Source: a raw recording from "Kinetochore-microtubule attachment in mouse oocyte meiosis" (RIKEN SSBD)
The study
The authors ask how the stability of attachments between kinetochores and spindle microtubules is controlled during meiosis I in mouse oocytes, looking at Aurora B/C kinase, the phosphatase PP2A-B56 and the stretching of bivalents (paired homologous chromosomes).

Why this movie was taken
It is one recording of a set comparing oocytes that express mNeonGreen-Nsl1 (Nsl1 is a kinetochore protein), PP2A-B56ε-mNeonGreen, or PP2A-B56ε-mNeonGreen-Nsl1, which joins the phosphatase subunit to Nsl1. Which one this oocyte had is not recorded; the file name lists only the first and third. Left: confocal fluorescence, maximum projection of 17 planes 1.5 µm apart; green is the fusion, magenta H2B-mCherry (chromosomes). Right: transmitted light, middle plane only. Field 30 µm, 0.068 µm per pixel; 90 frames about 10 min apart, 0 to 891.7 min. The stage at the first frame is not recorded. Whole-field jumps are probably microscope re-centring. Images are smoothed, with gamma 0.8 and one fixed contrast per channel, so a weak channel may show mostly background; bleaching is uncorrected. The projection hides depth.

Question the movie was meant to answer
Where is the green fusion over time, and how do the chromosomes behave and progress through meiosis in an oocyte expressing it?

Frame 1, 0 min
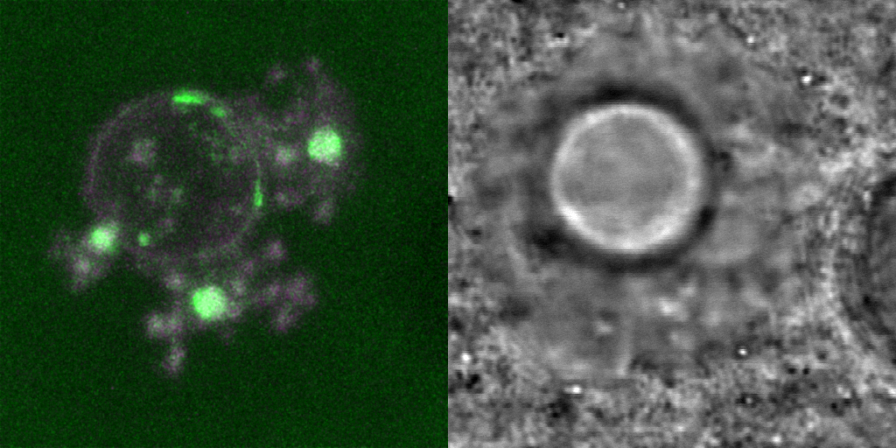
This is a fully grown mouse oocyte, normally held in prophase I with 20 bivalents inside a large nucleus, the germinal vesicle. When CDK1 activity rises, the envelope breaks down, chromosomes condense, and a spindle forms without centrosomes. Kinetochores must then capture microtubules so that each bivalent's homologues are pulled to opposite poles. Aurora B/C phosphorylates kinetochore proteins and destabilises attachments, while PP2A-B56 opposes it; as bivalents stretch, kinetochores move away from the kinase and attachments stabilise. Tethering B56ε to Nsl1 would test whether phosphatase placed at kinetochores stabilises attachments too early; Nsl1 alone would be the control. The frame cannot tell which fusion this oocyte carries.

The oocyte is still at the germinal vesicle stage: a smooth nucleoplasm, free of cytoplasmic granules, surrounds an intact nucleolus about 10 µm wide. H2B-mCherry shows diffuse chromatin forming a thin rim around the nucleolus, resembling the surrounded-nucleolus state typical of oocytes competent to resume meiosis, with more clumps beside it. The fusion concentrates in flattened patches on the nucleolar surface, probably clustered centromeric heterochromatin, and in three round bodies about 2 µm across. Those could be chromocentres or nuclear accumulations of overexpressed protein. Separate kinetochore pairs are not yet resolved.

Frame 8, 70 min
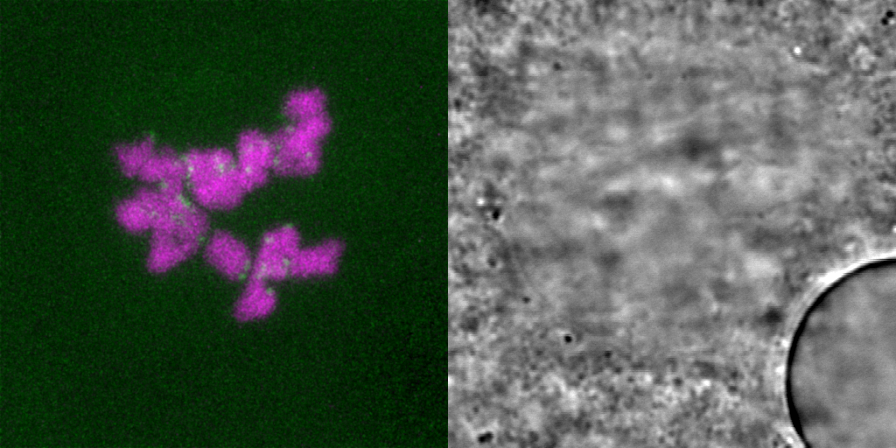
The oocyte has resumed meiosis: its nuclear envelope broke down between 30 and 40 min, most likely driven by rising CDK1 activity. The nuclear edge is still sharp around a full-sized nucleolus at 30 min and gone by 40 min, when the nucleolus has shrunk to about half its width; by 50 min it has dissolved. Chromatin that coated the nucleolus collapses inward, and from 50 to 70 min it condenses into short, thick bodies, probably bivalents, many still touching and not aligned. H2B-mCherry brightens strongly, through compaction and perhaps added histone.

The fusion's round bodies and nucleolar patches persist, dimmer, at 40 min, then resolve into clusters of small dots on the chromosomes by 50–60 min. This favours chromocentres, where several centromeres cluster, with the dots being kinetochores separating as bivalents individualise. The fusion lost from the bodies may disperse into the much larger cytoplasm, but the diffuse signal falls slightly instead of rising, so dilution and degradation cannot be told apart. Faint streaks among the chromosomes in transmitted light may be early spindle fibres, but microtubules are unlabelled.

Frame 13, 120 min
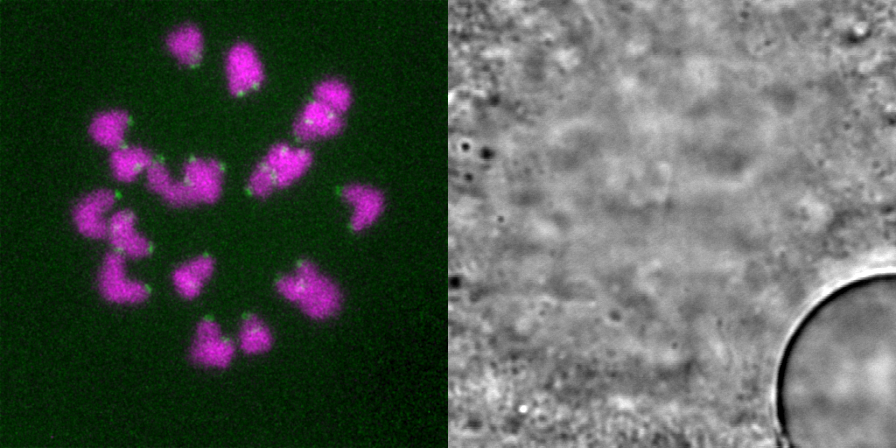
The oocyte is now in early prometaphase I. Its chromosomes resolve into separate bivalents by about 90 min, then drift outward more slowly, widening the group from roughly 16 to 23 µm by 120 min. They now lie around a mostly chromosome-free centre, with a few still inside it in projection. In other mouse oocytes, a growing ball of microtubules carries chromosomes to its surface, probably by motors pushing on their arms. That probably happens here, although the spindle is unlabelled.

Many bivalents bend into a V with a fusion dot near each tip, and most dots face the centre while the arms point outward. This supports reading the dots as kinetochores, since mouse centromeres lie at chromosome ends. It also suggests that both homologues' kinetochores face the same microtubule mass, not opposite poles. No plate or consistent stretching axis has formed, so stable bipolar attachment is not evident. The dots stand out better partly because the chromosomes overlap less.

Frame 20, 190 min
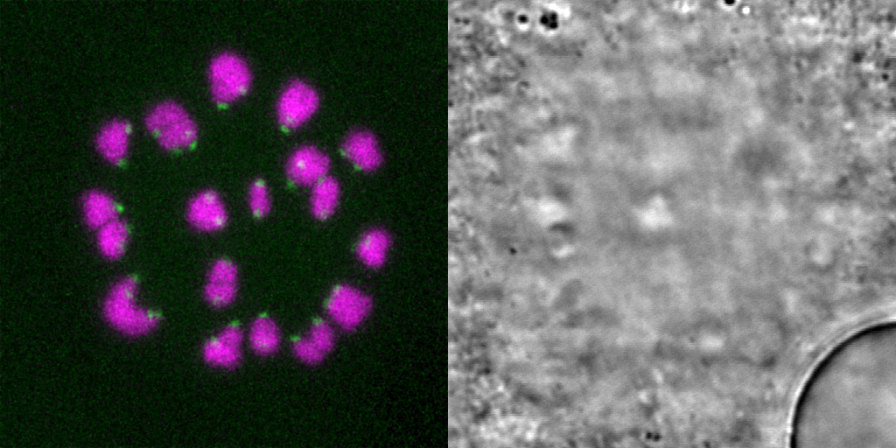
The oocyte remains in prometaphase I, and its outward expansion has stopped. Its bivalents separate from overlapping groups mostly between 130 and 160 min, then largely hold their places, forming a rounder ring about 21 µm across with a few bivalents inside. This would fit a microtubule ball that has stopped widening and holds chromosomes on its surface. The ring could also be a prometaphase belt seen end-on, an arrangement known in mouse oocytes (PMC12457643); the projection cannot separate these.

Rim bivalents still turn their fusion-marked kinetochores inward. Some inner ones show dots at opposite ends, and one is two-lobed from 170 min. Counting it as one gives 20, so early stretching between its homologues is likely, though tilt could contribute. Across the ring, kinetochore pairs share no axis, so widespread bipolar attachment is not evident.

The kinetochore signal is growing: the dots, measured above their surroundings, are about half as bright again as at 70 min, while diffuse fusion falls by more than half and H2B-mCherry stays nearly steady. The kinetochores are probably still recruiting the fusion as the soluble pool shrinks.

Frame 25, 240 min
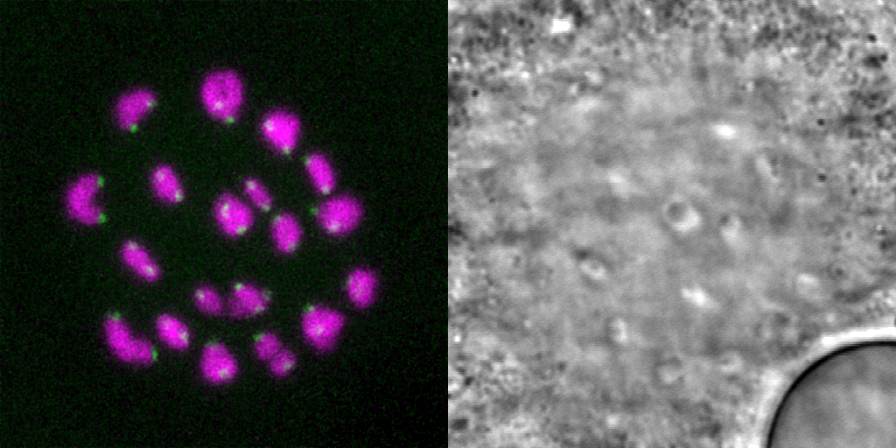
The oocyte is still in prometaphase I, but its bivalents have begun to reorganise. The group stays about 21 µm wide, while more bivalents now lie inside the ring; at least one leaves the rim between 200 and 220 min, moving about 5 µm inward in 10 min. Kinetochore-microtubule attachments or motors probably drive this.

By 240 min several inner bivalents are elongated, with fusion dots near both ends and similar diagonal orientations. This first hint of a shared axis suggests that the microtubule ball is becoming bipolar and beginning to bi-orient some bivalents. A common axis in the image plane also weakens the end-on belt reading.

Several rim bivalents remain V-shaped, with kinetochores facing inward, so attachment state probably differs across the group. The two-lobed bivalent stays pinched at 200 min, then a neighbouring bivalent moves in from the rim side and overlaps it from 210 min, so the extra lobe is the neighbour's. It is therefore better read as one bivalent under intermittent stretch than as two overlapping ones or as separated homologues. The fusion's kinetochore signal continues to rise, by roughly a fifth since 190 min, against a falling diffuse background.

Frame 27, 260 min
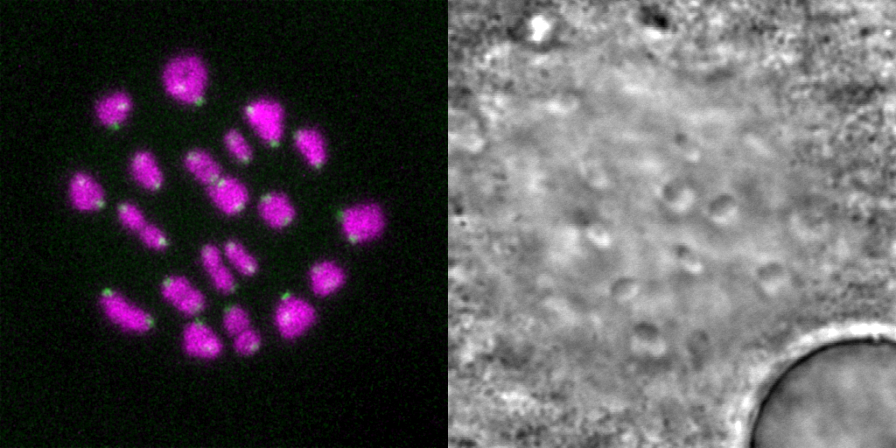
The microtubule ball is probably becoming a bipolar spindle, and bivalents across the group are now turning to its axis. By 260 min most inner bivalents point along the same diagonal, many with fusion-marked kinetochores at both ends. Two below the centre swing into parallel between 250 and 260 min. The pull appears to stretch some: one inner bivalent lengthens from about 3.5 to 4.5 µm and gains a waist, with a kinetochore at each tip, as expected when homologues are pulled apart but chiasmata still hold them.

At the lower rim, another bivalent is two-lobed at 240, compact at 250 and two-lobed again at 260 min, perhaps because tension fluctuates or it tilts. I count about 20 bodies, so homologues appear still paired.

Two V-shaped rim bivalents become compact and another straightens, while one on the opposite rim still turns both kinetochores inward. Bivalents remain spread along the axis without a plate, so orientation is preceding alignment. The fusion's dots have not clearly brightened.

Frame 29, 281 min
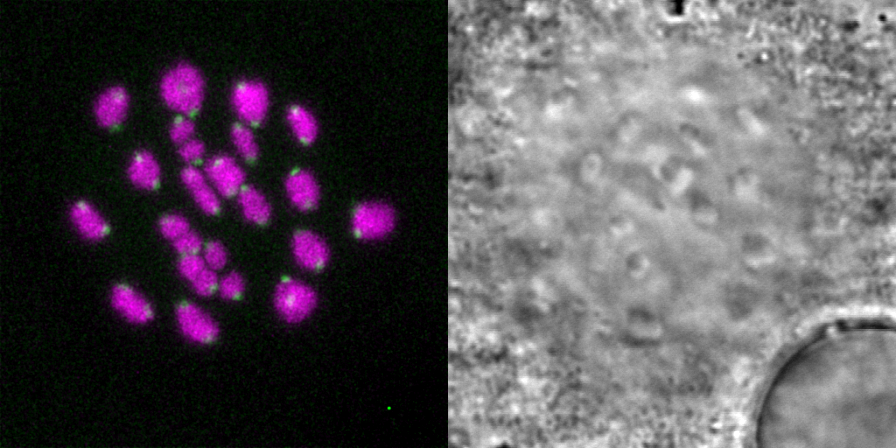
The forming spindle now bi-orients bivalents out to the rim and pulls harder on some inner ones. By 281 min most share the diagonal axis, with fusion-marked kinetochores near both ends; a lower-rim bivalent and two on the side facing the oil-like droplet lengthen along it.

Stretching remains unsteady. The inner bivalent waisted at 260 min is smoother at 271 and two-lobed again at 281, while one higher up is compact at 271 and then pinched. Tension fluctuating as attachments form and release could cause this, as could tilting. The lower bivalent that was compact at 271 probably gives the two small bodies at 281 min, about 2.4 µm apart with kinetochores outward. Counting them as one pair keeps the total at 20, so extreme stretching is likelier than anaphase, though early loss of its chiasma link is possible.

The inner bivalents crowd closer, but no plate forms. One outlying rim bivalent still turns both kinetochores inward, and the fusion's dots stay similarly bright.

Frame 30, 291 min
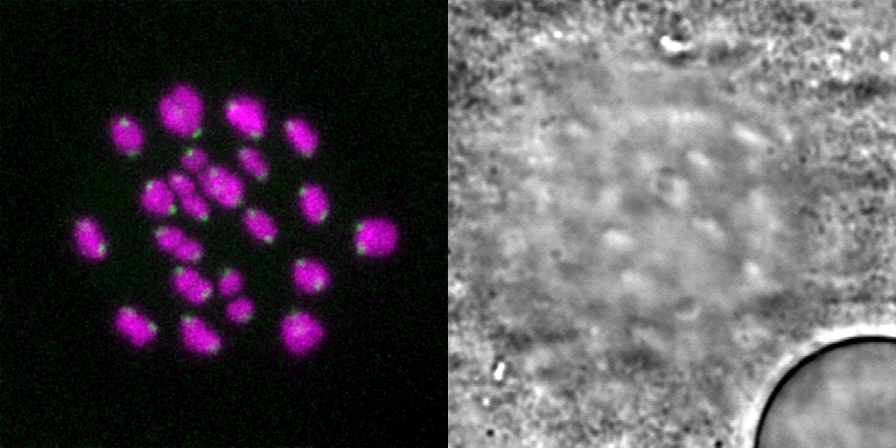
Tension on the inner bivalents keeps fluctuating, as if kinetochores are still gaining and losing microtubules. Of two touching two-lobed bivalents below the centre, the lower loses its waist as its kinetochores come closer (about 3.1 to 2.3 µm), while the upper stays pinched and rotates. A long, smooth bivalent higher up gains a waist without clearly lengthening. Such opposite changes suggest that each bivalent's attachments change independently, though tilting could shorten some in projection.

The two small bodies come slightly closer, from about 2.3 to 2.0 µm between centres, instead of moving poleward. That favours a stretched bivalent over separating homologues, but a surviving chiasma link is not proved. The upper pinched bivalent now shows one small body with one clear kinetochore dot; it probably shortened or tilted, or its partner lies behind a neighbour.

Most others keep the shared axis, the outlying bivalent still turns both kinetochores inward, and no plate forms. The fusion remains similarly bright at kinetochores.

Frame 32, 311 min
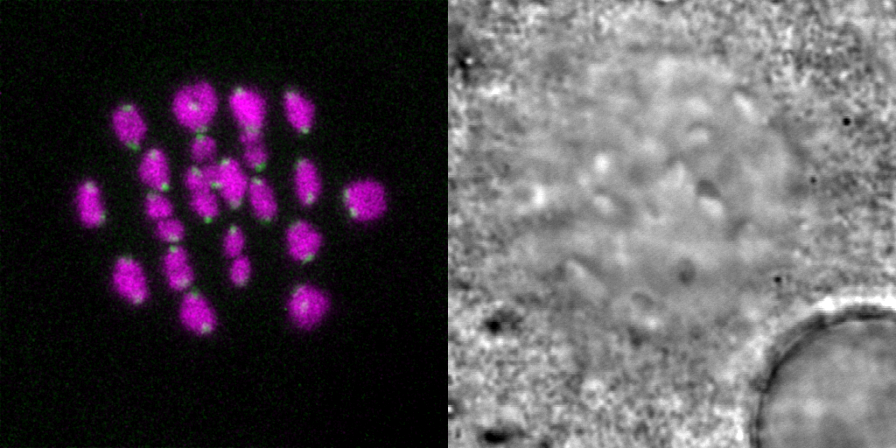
The spindle axis is still settling: the bivalents turn together by roughly 20–30° between 291 and 311 min. The rim chromosomes do not circle the group by the same angle, so this is more likely the bipolar axis swinging, with attached kinetochores following it, than the whole oocyte rotating. Their scatter around the new axis is no smaller than before, so the turn is shared without making them more parallel. The group also narrows slightly along that axis, by about 1 µm, but bivalents still stand in files, almost kinetochore to kinetochore, rather than in a plate.

Stretching persists. The two small bodies separate to about 2.3 µm at 301 min, then touch again at 2.0 µm, behaviour that further favours linked homologues. The upper one-dot body now has a probable partner, with its own kinetochore, emerging beside the neighbour that hid it; pairing them gives 20 bivalents, so there is no sign of anaphase.

The outlying bivalent still turns both kinetochores inward, and the fusion's kinetochore signal has not clearly changed.

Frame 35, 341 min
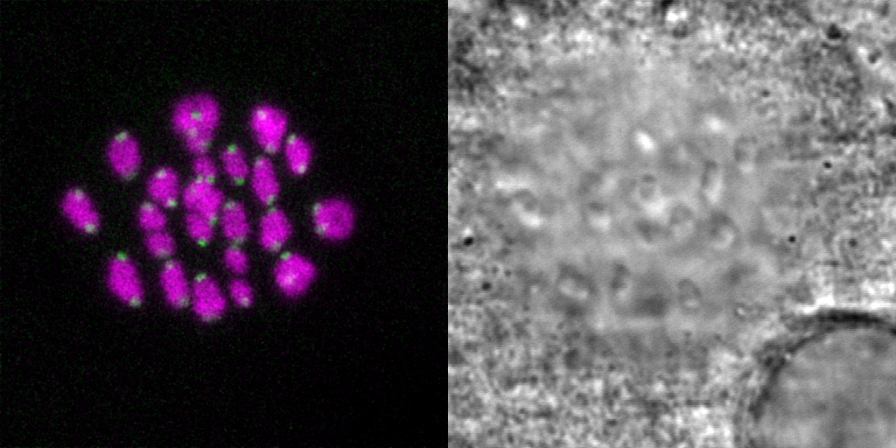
Congression is now visible: bivalents are moving toward the future spindle equator, probably as kinetochore pulling and motors pushing on the arms become balanced between the poles. Along the shared axis, the outermost bivalent centres draw together from about 14 to 12 µm by 331 min, then hold. The group stays about 20 µm wide, so it is flattening into a broad band, still several bivalents deep rather than a single plate.

The one-dot body and its proposed partner become a single oval bivalent with a kinetochore at each end by 331 min, supporting their pairing. The two small bodies separate from about 2.0 to 2.5 µm, then return to 2.3 µm. Their visible gap leaves chiasma loss possible, but they do not part steadily, and 20 pairs can still be counted, arguing against anaphase.

The outlying bivalent moves inward by 1–2 µm with both kinetochores on its inner face. They now lie one beyond the other roughly along the shared axis, so they may already face opposite poles, under little stretch, while the arms bulge outward; a side-on attachment to one pole remains possible. The fusion's kinetochore signal shows no clear change.

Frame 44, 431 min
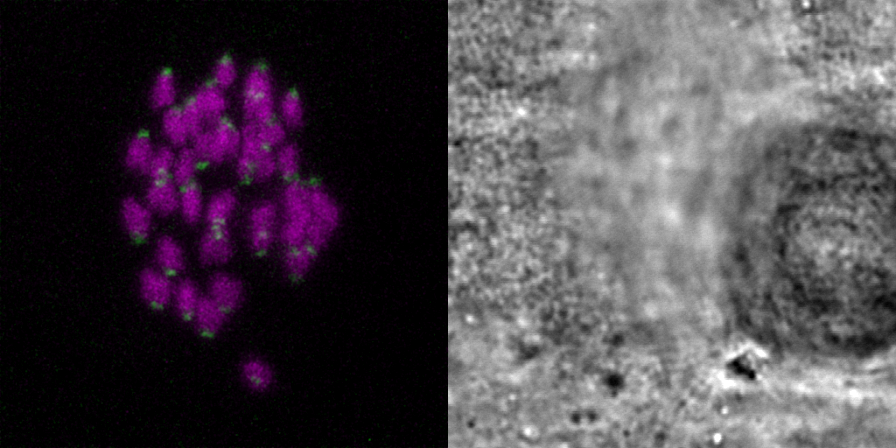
The oocyte has probably entered anaphase I without first forming a metaphase plate. Its earlier congression stalls: through 411 min bivalents remain spread about 12–13 µm along the spindle axis and stay short, mostly 2.5–3 µm. By 421 min several stretch to nearly 4 µm, with kinetochores drawn out at both tips. By 431 min there are clearly more than 20 bodies, many smaller, and the group lengthens from about 14 to 18 µm. Upper chromosomes tend to lead with kinetochores on one side and lower ones on the opposite side, as expected when homologues part. Probably APC/C has activated separase, which cleaves arm cohesin. The outlying bivalent's two kinetochores, close together through 411 min, also move toward opposite sides, so it probably was bi-oriented.

Because bivalents started at different positions, the two sets still intermingle. One chromosome lies well ahead of the rest, probably from the two-body pair, which stood nearest that pole; it may have been a univalent, or simply have had a head start.

The fusion stays on kinetochores and stands out against an almost empty background, although its dots are about a quarter dimmer than at 341 min, while H2B-mCherry dims by about a third. In other mouse oocytes a few misaligned bivalents do not block anaphase I (PMC3898714), so misalignment does not identify the fusion.

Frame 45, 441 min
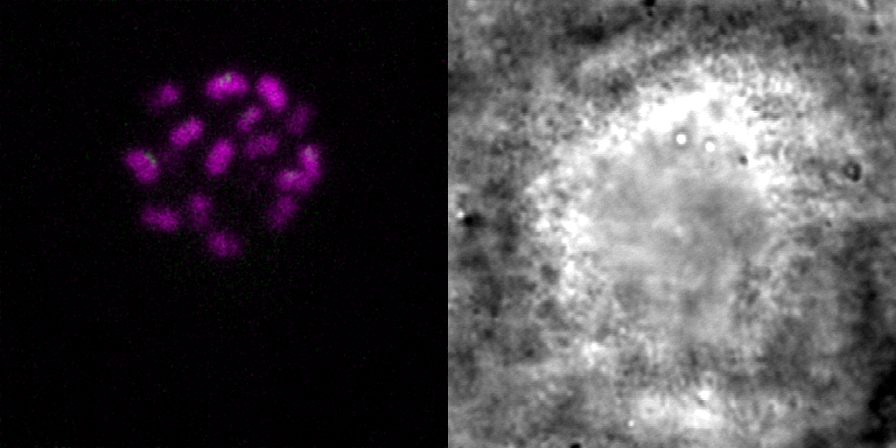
The fusion drops sharply at the kinetochores as anaphase I proceeds: its dots fall to about a fifth of their brightness within 10 minutes, with clear signal left on only a few chromosomes. H2B-mCherry changes little over the same step and the chromosome bodies stay distinct, so defocus alone is a poor explanation. The fusion probably starts to leave kinetochores as CDK1 activity falls, although a change of view may hide some dots. In mouse spermatocytes several outer kinetochore proteins likewise disappear by telophase I (PMC2652116).

How far the chromosomes have moved cannot be judged, because the recording now samples a different depth or views the oocyte from another angle. The oil-like droplet has lost its outline, leaving only dark shading at the side where it lay, and a granule-free region about 12 µm wide lies near the chromosomes.

Only about 15 chromosome bodies remain visible, in a loose disc roughly 13 µm across with no shared axis. If the spindle is now seen nearly end-on, this could be one set of separated homologues, and the clear region would be spindle, which excludes organelles. Equally, these could be a slice of the mixed group, with the rest, including the chromosome that lay ahead, outside the imaged volume.

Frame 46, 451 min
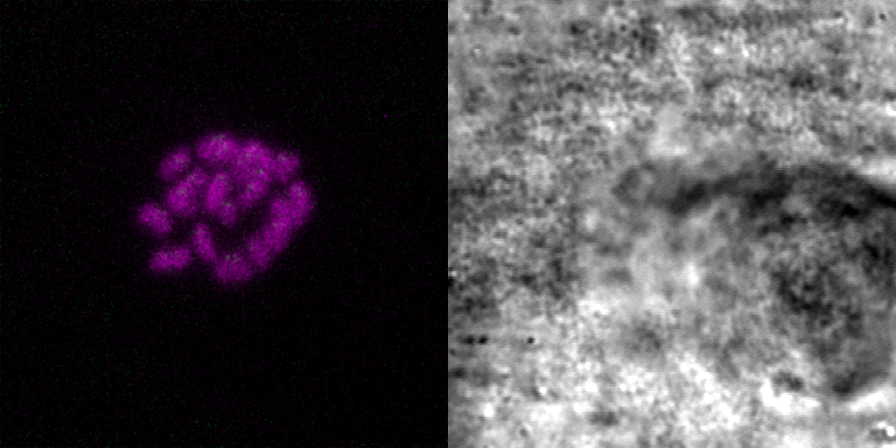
The chromosomes in view are gathering more tightly, which supports the idea that they are one set of separated homologues seen roughly end-on in late anaphase I. The pattern seen at 441 min is largely still recognisable, moved bodily by about 3–4 µm and packed closer: the group shrinks from about 13 × 13 to 12 × 10 µm, and neighbours that stood apart now touch. Microtubules converging toward a pole would draw a set together like this. Because it narrows more in one direction, tilting may contribute.

Chromosomes missing from the opposite rim now form a crowded arc, bringing the count to roughly 18–20, close to the 20 expected in one set. That makes a random slice of the mixed group less likely, although the partner set is not seen.

A dark arched boundary reappears beside the chromosomes in transmitted light, on the side where the oil-like droplet lay at 431 min; it is probably that droplet, out of focus, and not a forming polar body. The fusion remains weak at kinetochores, about a quarter of its 431 min level, while H2B-mCherry does not fall, so loss from kinetochores is likelier than simple dimming.

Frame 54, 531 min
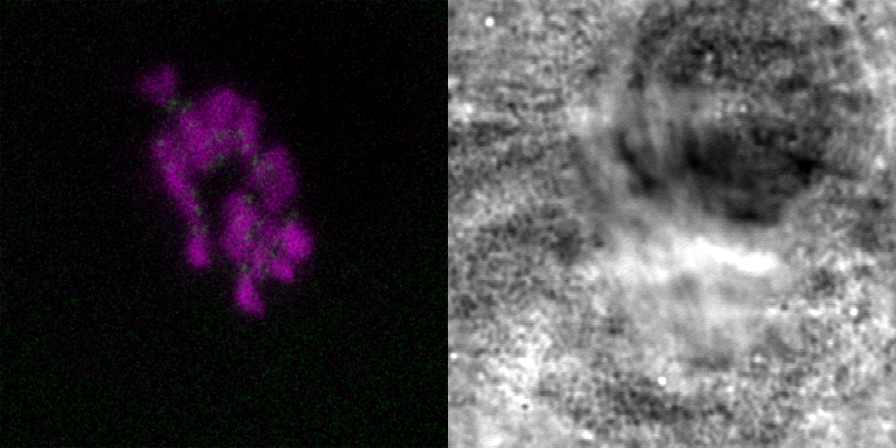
The oocyte is passing through telophase I, and the chromosomes in view then start to regroup for meiosis II. The set packs into a nearly solid mass about 9 µm wide by 481 min and stays so through 501 min. It starts to loosen at 511 min, and by 531 min it spans about 18 µm along its long axis, with separate bodies at its edges. In other mouse oocytes, chromosomes stay condensed and a new spindle forms without an interphase; microtubules probably spread this set similarly, though tilting may exaggerate its length.

Polar body extrusion is not seen directly, and the partner set is outside the view. The round body about 15–16 µm across beside the chromosomes is most likely the oil-like droplet again: it has a similar width, carries no H2B-mCherry, and follows on from the dark, blurred form that the droplet had taken by 431 min.

The fusion returns to kinetochores. Its dots, faintest at 441–471 min, brighten about twofold or more by 511 min and remain visible among the chromosomes at 531 min, though far below their meiosis I level. This fits kinetochores being rebuilt for meiosis II as CDK1 activity recovers. Compaction followed by reopening strengthens the anaphase reading.

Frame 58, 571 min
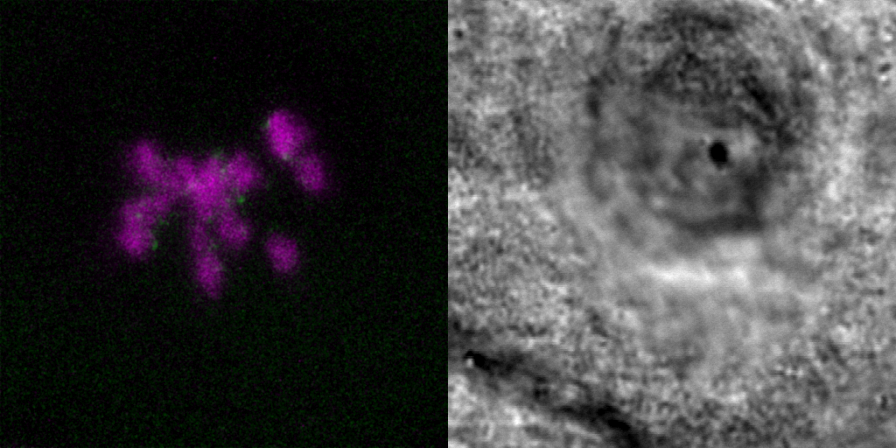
The chromosomes we are following are in a disordered, prometaphase II-like state: they stay condensed and separate further, but form no plate. The elongated mass opens into distinct bodies by 541 min, then becomes a broader cluster about 14 by 13 µm. One chromosome stands apart from 551 min, and two more clearly detach by 571 min. Microtubules probably push and pull them individually as a second spindle forms, though it remains unlabelled.

A second chromosome group enters the field at 541 min, about 17–20 µm away, and drifts back out by 571 min. It is probably the partner homologue set, supporting completed segregation, although only a few bodies are seen. At 551 min it lies beyond a curved boundary that looks like a cell edge, and by 571 min the oocyte's cortex is seen on that side. The partner set is therefore probably in the first polar body, and the followed set is the oocyte's own, embedded in granular cytoplasm beside the droplet.

Faint fusion dots persist on several chromosomes, consistent with some remaining at kinetochores, while the diffuse signal starts to rise again.

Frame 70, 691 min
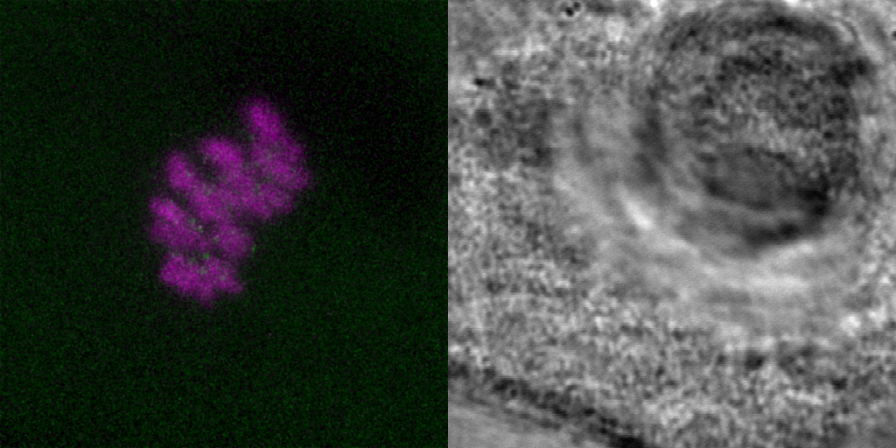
The chromosomes are congressing into a broad, plate-like band, consistent with a bipolar meiosis II spindle. The lone chromosome rejoins the group by about 611 min, and the outlying pair draws in by 631 min. Two bodies stand apart at 651 min but are back by 671 min, so alignment is still unsteady or the spindle tilts.

By 691 min the band is about 14 µm long and 6–8 µm deep, with many chromosomes lying parallel across it and fusion dots mostly in its interior. That fits sister kinetochores near an equator with arms pointing outward, though separate sister dots are not resolved.

Diffuse fusion signal rises about threefold in the cytoplasm from 571 to 691 min, perhaps because the oocyte keeps translating it, while the kinetochore dots stay about as faint as before. The extra soluble protein is therefore not clearly loading onto kinetochores. The signal stays low over the round body, as it was over the oil-like droplet in the first hours, which fits a droplet that excludes protein. No anaphase II is visible.

